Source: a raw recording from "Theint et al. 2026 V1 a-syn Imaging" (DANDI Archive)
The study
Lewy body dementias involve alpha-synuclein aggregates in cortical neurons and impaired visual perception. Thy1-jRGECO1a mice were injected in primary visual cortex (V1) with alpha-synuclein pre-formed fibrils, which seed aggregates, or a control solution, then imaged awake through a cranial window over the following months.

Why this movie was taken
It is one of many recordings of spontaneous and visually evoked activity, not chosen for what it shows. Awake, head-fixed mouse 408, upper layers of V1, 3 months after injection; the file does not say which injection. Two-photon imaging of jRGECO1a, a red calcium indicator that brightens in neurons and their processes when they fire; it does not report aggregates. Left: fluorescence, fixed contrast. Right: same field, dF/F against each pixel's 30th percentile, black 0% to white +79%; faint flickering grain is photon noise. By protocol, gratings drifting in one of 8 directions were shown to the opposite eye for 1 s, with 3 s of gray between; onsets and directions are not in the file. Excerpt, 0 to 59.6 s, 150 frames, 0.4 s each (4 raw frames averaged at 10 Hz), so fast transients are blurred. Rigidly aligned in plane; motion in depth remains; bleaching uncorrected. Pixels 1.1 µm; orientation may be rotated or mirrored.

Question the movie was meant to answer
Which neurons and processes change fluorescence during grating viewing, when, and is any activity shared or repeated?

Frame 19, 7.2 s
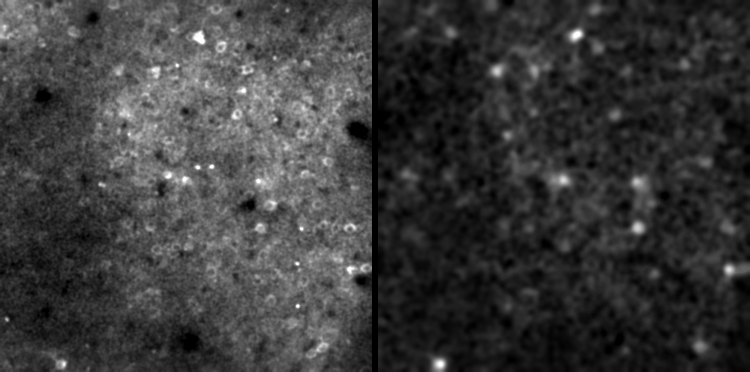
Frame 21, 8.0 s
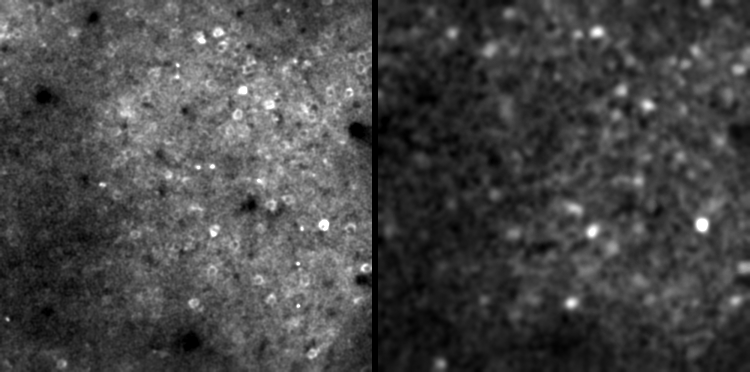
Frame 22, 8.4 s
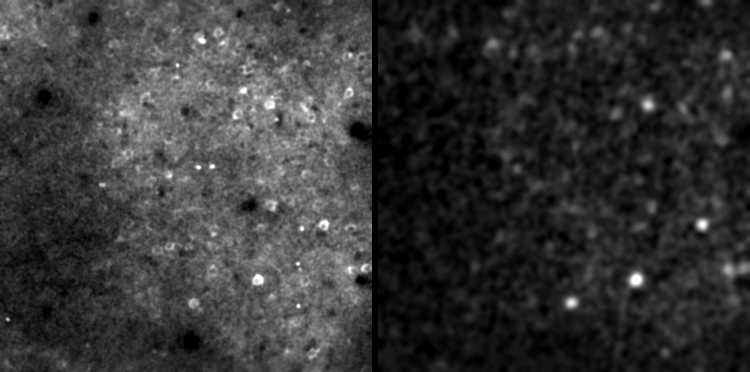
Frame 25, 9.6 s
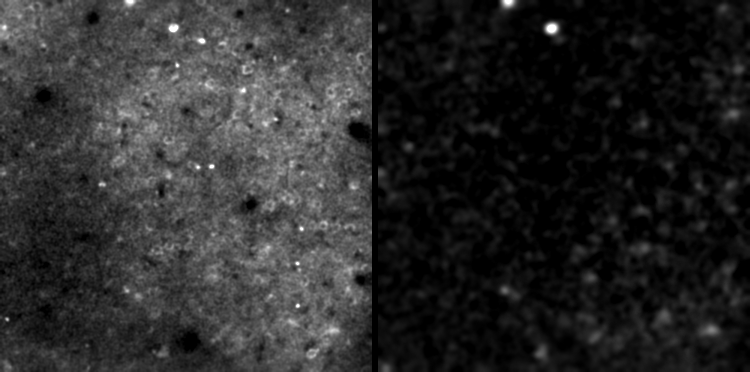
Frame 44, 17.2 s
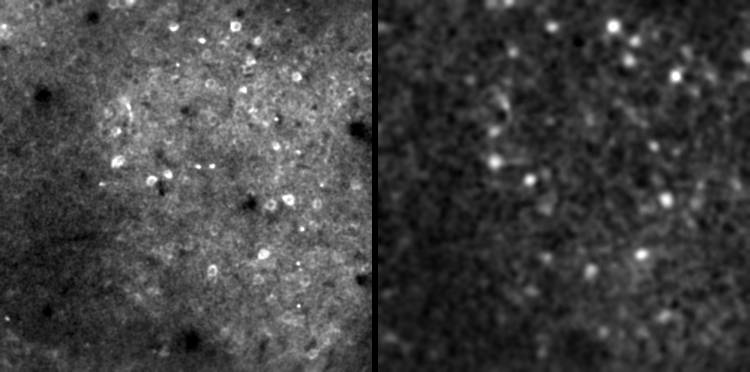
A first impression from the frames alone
Deep population lulls seem to keep a phase in the 4 s cycle, although broad rises do not. The deepest lulls in the notes (6.4, 10.8, 18.4, 34.0, 50.4 and the start of the last at 58.0 s) all fall 2.0 to 2.8 s into successive 4 s periods of the excerpt. Milder lulls at 4.0, 32.0, 40.4 and 52.0 s fall at 0.0 to 0.4 s. The broad rises (2.4, 8.0, 17.2, 28.8, 47.6, 51.2, 57.2 s) are scattered. This corrects the summary's statement that lulls keep no phase. The two low phases lie roughly between the two groups of locked cells, so each group's activity may be followed by a trough, either passive (drive ends) or active (inhibition or synaptic depression after a response). If so, the stimulus sets when the network can be silent more reliably than when it is loud. Caveats: the lulls were picked by eye, the 2.4 s rise falls in the deep-lull window, and I did not test against chance.

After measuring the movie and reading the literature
Quiet and loud moments both follow the gratings
In one minute of awake mouse visual cortex, field-wide lulls recur at a preferred point of the 4-second grating cycle, but field-wide rises tend to be timed to it too, as an ordinary visual response added to background fluctuations would produce.

The tests this claim most needs cannot be run: grating onsets, long gray baselines and inhibitory-cell recordings are absent. So 'after the response' and any mechanism remain untested. The test of its central contrast could be run, and came out against it.

The neuropil here swings by more than ten per cent. All six listed lulls are real. Neuropil is below its mean in 13 of 15 cycles at 2.0 s, and the cycle shape holds between halves of the clip (r = 0.83). The deepest frames cluster more than in any of 3,000 surrogates. It is a tendency, not a rule: 9 of 15 cycles have a deep low in that window, and clustering of separate minima is lost if ten are taken rather than six (p = 0.24). The milder lull phase at 0.0-0.4 s is not supported.

Rises keep time too. Neuropil is above its mean in 13 of 15 cycles at 0.8 s, and 1 of the 22 highest frames falls at 1.6-2.8 s, against 17 of the 22 lowest. In the first reader's favour, individual peaks are poorly clustered and the highest frames only marginally so (p = 0.058). But the difference between lows and highs includes zero, and a fixed cycle added to random fluctuations gives as large a difference in 20% of simulations.

Of four other grating recordings, three are locked at 4 s, in both lows and highs, and one is not. The single black-screen recording, same mouse a month later, is not locked, though its lulls are nearly as deep. Significant lull-over-rise asymmetry appears in 0 of 5 grating recordings.

The plain reading is a periodic visual response added to spontaneous fluctuations. It carries about a quarter of the variance. Lulls of this depth need no grating; the grating seems to bias when they come. 

Averaging and detrending did not produce the rhythm: it survives other detrends, and the identically processed black-screen movie lacks it. Light leak, gain and focus are unlikely but not all excluded: vessels scale in proportion to surroundings, static-spot evidence rests on two unsaturated spots, and one brightness test was ambiguous. Soma onsets agree only weakly and peak at 3.2 s rather than with the neuropil.

Active suppression remains possible. The trough lies below the preceding level in 12 of 14 cycles, but does not follow the size of the preceding peak.

The nearest paper opened, PMC5519560, already shows grating-driven, coherent V1 neuropil. What remains is the phase of the lowest frames, expected from that. The source preprint could not be opened. This corrects the notes; it is not a new phenomenon.

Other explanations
1. Active post-response suppression (inhibition or synaptic depression): about 30% as a contributor; not separable here. For: trough (-4.0%) is below the 3.2-0.4 s level (+1.1%) in 12 of 14 cycles, p = 0.002; published jRGECO1a half-decay is 110-180 ms. Against: trough does not follow the preceding peak (rho = -0.11, p = 0.69); the reference level may itself be a response. The needed tests (recorded onsets, long gray baseline, inhibitory-cell imaging or silencing) cannot be run.
2. Lulls locked but rises free (first reader): about 7%. Point estimate is in its favour here, but CI includes zero, an additive model suffices, and it is not significant in 0 of 5 grating movies.
3. Chance: under 2% for a 4 s component in this clip.
4. Light leak, laser gain or focus: about 4%. Vessel and surround scale in proportion (1.04 vs 0.96), not equally in counts (203 vs 344). Shift r = -0.04; image correlation is not lower in lulls. Two unsaturated static spots change 0.34 and 0.43 as much as neuropil; three others are near saturation and uninformative. Against dismissal: the block intercept for the locked part is positive (+148), as leak would give, though retinotopic differences also would.
5. Haemodynamic absorption: about 5%; drops take 0.4-0.8 s, fast for blood, but no blood signal was measured.
6. Movement or arousal timed to gratings: not testable.

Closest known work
Nearest: PMC5519560 (opened, passages read). Same: layer 2/3 neuropil in mouse V1 strongly driven by gratings, more reliable than somata, with fluctuations coherent over at least 200 µm. Differs: OGB and GCaMP6s; lull timing not described in the passages read. What is left as new: only the phase of the lowest frames, which follows from a periodic response plus fluctuations.
PMC11002944 (opened, passages read): calcium depression after activation in Thy1-GCaMP6s visual cortex; 10 s microstimulation or LED flicker, analysed over tens of seconds. 
PMC6181368 (opened, passages read): Thy1-jRGECO1a grating responses and half-decay; somata, no lulls. 
PMC6971207 (opened, passages read): neuropil analysed separately, inhibition proposed to cut later activity; layer 4, phase reversals. 
PMC10849505 (opened, passages read): timed layer 2/3 responses; no lull analysis found.

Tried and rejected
Phase of all local minima (R = 0.05): swamped by small dips. Block intercept as leak test (+148): ambiguous, so vessel-versus-ring was used. Stimulus onset from raw frame numbers: p = 0.11. Peak-to-trough coupling: null. Mean soma signal by phase: flat; soma onset chi-square is unreliable, since it is also 'significant' (p = 0.04) in the black-screen movie where the roll test is not (0.31). 
Detrending cannot explain the result: without it R low/high = 0.51/0.31, with 4 s 0.51/0.25, with 20 s 0.57/0.28. 
Could processing have made it? Single plane, so no projection. Averaging 4 raw frames makes 4 s exactly 10 frames, but that creates no rhythm, and the identically processed black-screen movie has none. It does blur onsets. The clip is 600 of 1,500 raw frames; the other 900 were not available, so persistence outside this minute is untested. Display gamma was inverted; saturated pixels were excluded in checks.

